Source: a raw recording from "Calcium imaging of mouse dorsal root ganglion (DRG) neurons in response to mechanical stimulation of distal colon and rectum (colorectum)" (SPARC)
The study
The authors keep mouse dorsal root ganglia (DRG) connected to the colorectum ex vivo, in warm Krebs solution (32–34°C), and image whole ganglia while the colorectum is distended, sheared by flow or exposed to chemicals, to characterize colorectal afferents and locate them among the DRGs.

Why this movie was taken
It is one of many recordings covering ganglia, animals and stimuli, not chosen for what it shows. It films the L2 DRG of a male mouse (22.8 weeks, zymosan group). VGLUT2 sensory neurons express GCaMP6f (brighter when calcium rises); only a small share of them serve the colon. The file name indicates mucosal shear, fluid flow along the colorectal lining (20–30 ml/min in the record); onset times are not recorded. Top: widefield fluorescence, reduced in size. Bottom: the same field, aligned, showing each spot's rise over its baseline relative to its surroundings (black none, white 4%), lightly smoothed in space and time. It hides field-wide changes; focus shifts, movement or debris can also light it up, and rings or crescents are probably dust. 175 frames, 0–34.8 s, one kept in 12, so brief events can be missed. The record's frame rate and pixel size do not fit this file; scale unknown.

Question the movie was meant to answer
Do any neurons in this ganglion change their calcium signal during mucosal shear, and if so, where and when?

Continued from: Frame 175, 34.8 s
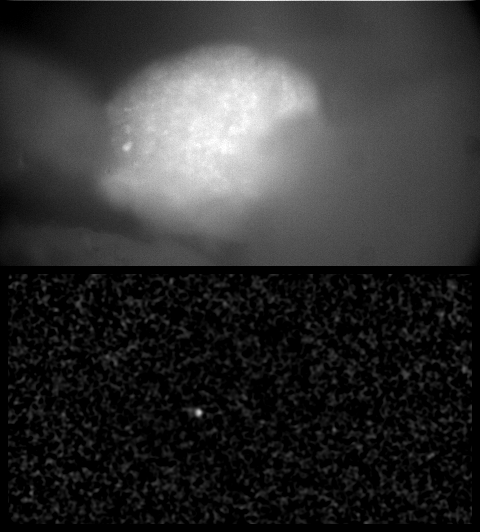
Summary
Sensory neurons in the L2 ganglion carry signals from peripheral endings; spikes reaching a soma admit calcium, which brightens GCaMP6f until buffering and pumps clear it. Two neurons were convincingly and repeatedly active while most others showed no distinct rise. The first, just inward of the brightest resting cells, was active weakly at 3.6–5.2 s, strongly at 6.2–9.4 s and 10.6–14.6 s (rises of about 6% over its surroundings), then after a long silence at 28.6–29.4 s and 31.6–33.6 s. Its long plateaus suggest spike trains. The middle neuron fired in short bouts at 0.0, 2.4, 3.4–5.4, 7.6–9.4, 14.8, 18.4–20.0, 26.2–28.6, 30.0–31.0 s and from 34.0 s to the end; its position is the same in each. A third soma beside the brightest resting cells fired once, at 3.6–5.6 s, and it fires repeatedly in other recordings of this ganglion. Weaker candidates are the slowly fading upper-margin spot, a fourth soma near 12 and 30 s, a spot near 25.8 s, and the middle cell's neighbour at 28.2 s. The ganglion was still until 5.4 s, was tugged rhythmically from 5.6 to 27.0 s, strongest at first, and then settled.

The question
Partly answered. Calcium changed clearly in the first neuron (for example 7.2, 11.8 and 32.2 s), the middle one (4.2, 8.6, 19.2, 26.6 and 34.4 s) and, once, the third (4.6 s). Stimulus timing is not recorded, but the tugging from 5.6 to 27.0 s probably marks the flow: two other shear recordings show a displacement or rhythmic shaking lasting about 22 s, and a distension recording shows stepwise displacements instead. On that reading, no cell responded to shear alone. The first and middle neurons fired before, during and after the tugging; the middle cell was active for less of the time during it, and the third was silent. The best candidate for a shear effect is the first neuron, which rose about half a second after the tugging began and had its two strongest bouts in its first nine seconds. It was silent for the remaining twelve, and fired again once it ended. Mucosal afferents are reported to be generally silent at rest and to burst on mucosal stroking (PMC6288476), which these cells do not match. The same somata also fire in a distension recording of this ganglion, including two of them before any visible displacement, so spontaneous activity fits well. Nothing shows that any of them serves the colon, and field-wide or very brief changes could be missed.

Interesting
1. The first neuron's bouts during early tugging reached about three times the height of its earlier one. Shear may have raised ongoing firing, with adaptation afterwards, or this may be chance in an irregular cell. Low to moderate confidence, from one trial. Test with many repeats of logged flow against equal periods without flow.

2. The two neurons discharge differently: the first often holds calcium up for about two seconds, whereas the middle one gives bouts that fall to a third within about 0.6–1 s. They could be different afferent types or simply fire differently. Moderately sure. In similar ganglia GCaMP6f resolves single spikes up to about 4 Hz at 100 frames per second (PMC6513768), so full-rate traces of this recording could separate trains from single spikes.

3. The middle cell rose as the first was ending near 8.6, 14.8 and 34 s, but shifting the two records against each other gives as many matches about 30% of the time. Dye coupling between DRG neurons rose from 0.7% to 12.1% after colitis in mice (PMC4602093), so coupling is possible, but this movie gives no evidence for it. Test in long recordings, then block gap junctions.

4. The tugs came about every 0.6–0.8 s, far faster than the roughly 9.5 per minute ripples of rat colon (PMC3618275), so a pulsing pump is likely. Neither neuron's signal followed individual tugs. Test by logging flow and using pulse-free perfusion.

